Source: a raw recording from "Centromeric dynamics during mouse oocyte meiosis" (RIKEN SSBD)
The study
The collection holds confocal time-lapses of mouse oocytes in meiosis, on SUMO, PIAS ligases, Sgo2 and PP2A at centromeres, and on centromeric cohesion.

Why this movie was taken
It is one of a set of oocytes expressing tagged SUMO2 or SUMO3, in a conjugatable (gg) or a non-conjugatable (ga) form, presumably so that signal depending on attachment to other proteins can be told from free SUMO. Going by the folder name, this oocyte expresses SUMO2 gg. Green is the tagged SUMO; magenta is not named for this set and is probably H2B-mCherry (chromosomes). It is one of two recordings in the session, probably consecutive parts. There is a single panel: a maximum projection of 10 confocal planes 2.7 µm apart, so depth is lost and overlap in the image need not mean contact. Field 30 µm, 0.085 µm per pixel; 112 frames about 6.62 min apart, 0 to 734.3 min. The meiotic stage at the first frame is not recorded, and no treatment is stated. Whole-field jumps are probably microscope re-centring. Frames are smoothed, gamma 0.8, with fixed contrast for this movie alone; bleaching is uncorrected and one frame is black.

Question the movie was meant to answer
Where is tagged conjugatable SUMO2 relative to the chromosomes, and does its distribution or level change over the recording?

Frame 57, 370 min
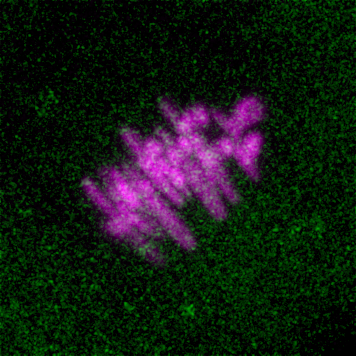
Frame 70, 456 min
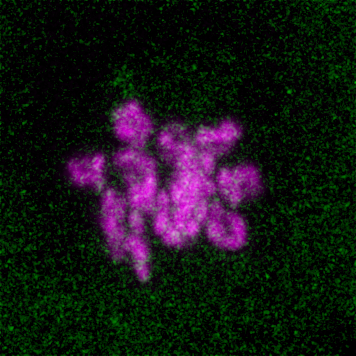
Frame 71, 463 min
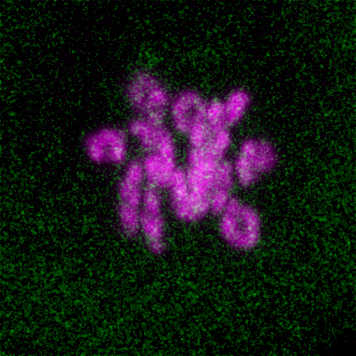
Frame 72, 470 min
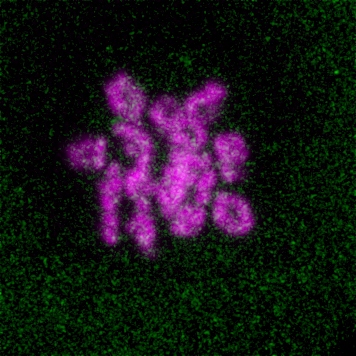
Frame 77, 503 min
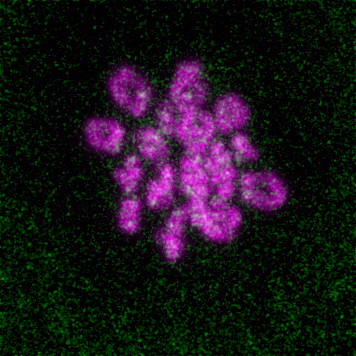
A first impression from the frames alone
The presumed spindle poles may swap sides, so the spindle may turn right over in depth instead of tilting and returning. At 370 min the array has one SUMO2 patch on one side and a pair on the other. The single patch turns with the rods and nears the array by 456 min. A haze lies at that margin at 476-490 min and among the marginal bivalents at 496 min. A compact patch then emerges from a different margin at 536-542 min and moves out to about 14 µm, roughly opposite where the single patch was last seen. From 602 min that side has one patch and the other side has two. If the one-versus-two asymmetry identifies the poles, one pole passed over or under the chromosomes. The notes describe the spindle swinging back into view, which would not exchange the sides. The patch is not tracked continuously at 503-530 min, and pole structure could change, so the flip is inference. If real, a recovered plate would not mean recovered orientation.

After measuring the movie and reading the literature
Spindle ends swap sides, maybe by cell rolling
In one maturing mouse egg (1 of 1 in which it could be followed), the end of the division apparatus that first lay at upper left probably passed over or under the chromosomes and came out at lower right, but the cell edge changed sides too, so the whole egg may simply have rolled over.

Two tests that would decide this, pole depth in the z-stack and the whole cell outline, cannot be run on this projection, and my formal tests of continuity were weak. The claim rests on one event in one oocyte, the only one of those opened where it could be followed.

Before the chromosomes were seen end-on as a rosette, one SUMO2 patch lay beyond the upper-left face of the plate and two beyond the lower-right face. Afterwards the lower side mostly had one and the upper side two, with extra lower-right spots at frames 87-88 and 104-110. They lie 10-14 um out on the rod axis, so I take them to be at the spindle poles; there is no pole marker.

Between these views a compact excess is the strongest signal in the array, near the line from upper left to lower right, in 10 of 12 frames from 76 to 87; it is ambiguous at 79-80 and not the strongest at 72-75. Upper-left signal falls as lower-right signal rises. Against this, automatic tracking succeeded in 4 of 6 forward and 2 of 6 backward settings, only 3 of 6 when truncated, and a return path scored almost as well as a crossing.

Two of two followed bivalents, with hand-placed ends, turn their greener tip away from the crossing pole before and after, within about 50 deg. A dark cytoplasmic zone on the single-pole side moves from upper left, through a ring, to lower right. I put a side swap in the image at about 0.75.

A turn within the cell is much less sure. The cell edge is at lower right at frames 54-72 and at upper left from about frame 96, so the two-patch pole faces the visible edge both times. A whole oocyte rolling under a microscope that keeps the chromosomes centred would explain this. The roll is inferred: the edge is out of the field in between, and the background gradient is unsteady later. I give rolling, or cell and spindle turning together, 0.53; a turn inside a still cell 0.22; no swap 0.25. A focus shift that hid one pole and revealed the other could also imitate a swap.

The first reader's point therefore holds, probably, in image coordinates only: a recovered plate need not mean recovered orientation in the image. None of three other long movies could test it. The source paper was not found. The nearest paper opened, on rotation in activated meiosis II oocytes, concerns a different event.

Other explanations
1. Spindle turned over inside a stationary oocyte (about 0.22). For: mechanically possible; a spindle crossing from one cortex to another would also change the visible edge. Against: it must explain the exchange of edge and dark zone with the same pole facing the edge afterwards. Not testable here without the cell outline.
2. No swap: tilt and return, with patches merging or splitting (about 0.25). For: acentriolar MTOCs fragment and merge (abstract); a second lower-right patch at frames 87-88; the return path scores almost the same (2.66 v 2.77) and the stay-at-lower-right path close; the single patch is not the strongest peak at frames 72-75. Against: upper-left signal lost as the lower-right one appears; 2 of 2 followed bivalents and the dark zone reverse.
3. The signal at frames 78-81 is only chromosome-bound SUMO foci. Possible for those frames; it does not explain frames 76-77 and 82-87, where the patch lies in gaps or at the margin. If true, it removes the link but not the exchanged sides.
4. Projection. The maximum projection loses depth, so it cannot tell over from under, and could let a near pole fade while the far one appears if the focus shifted; that would imitate a swap. Not excluded; counted within rival 2.
5. Noise, splicing or display. Unlikely: patches persist over tens of frames; the black frame (49) lies outside the interval. Mean green rises from about 20 to 114, so brightness was not used as identity.

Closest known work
Nearest opened: PMC8448345 (passages), mouse oocyte spindle rotation after meiosis II activation, driven by furrow ingression and cortical attraction of DNA, with stochastic direction. Same: a spindle changing orientation in a live mouse oocyte with H2B-mCherry. Different: anaphase II, about 50 deg at the cortex. What would be left as new is only a near half-turn of the poles before anaphase in this movie, and only if it occurred relative to the cell, which is not shown.
PMC9194678 (opened, passages): SUMO with nucleolus and pericentromeric heterochromatin in maturing oocytes; the passages read do not describe pole patches or rotation.
PMC4501430 (abstract only): acentriolar MTOCs fragment, regroup and merge into two poles, so patch number can change; no pole swap in the abstract.
PMC6959240 and PMC8077531 (abstracts only): actin-based meiosis I spindle migration; no side swap in the abstracts.
PMC4616058 (abstract only): SENP3 and gamma-tubulin in oocyte spindle assembly; no SUMO pole tracking in the abstract.

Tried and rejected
Azimuth kymograph of patches outside the chromosomes (worked). Following the margin haze as the pole: it goes round the right margin and ends as the faint elongated patch at frame 87, while the compact patch goes through the array; the haze is not explained. Optimal-path linking with rotated endpoints, return paths and free ends: only weakly for a crossing; forward tracking fails with a 12 px step, backward tracking fails in 4 of 6 settings. Fixed path predicted from outside frames: not decisive (rank 4 of 34). Chromosome outline alone cannot tell return from crossing, because a flat plate projects the same way in both (geometry, inference). Not run: a direct test of cell rolling (edge out of field, no transmitted light), pole depth (no z-stack), and the last two literature searches, on oocyte rolling and SUMO at MTOCs (limit reached).

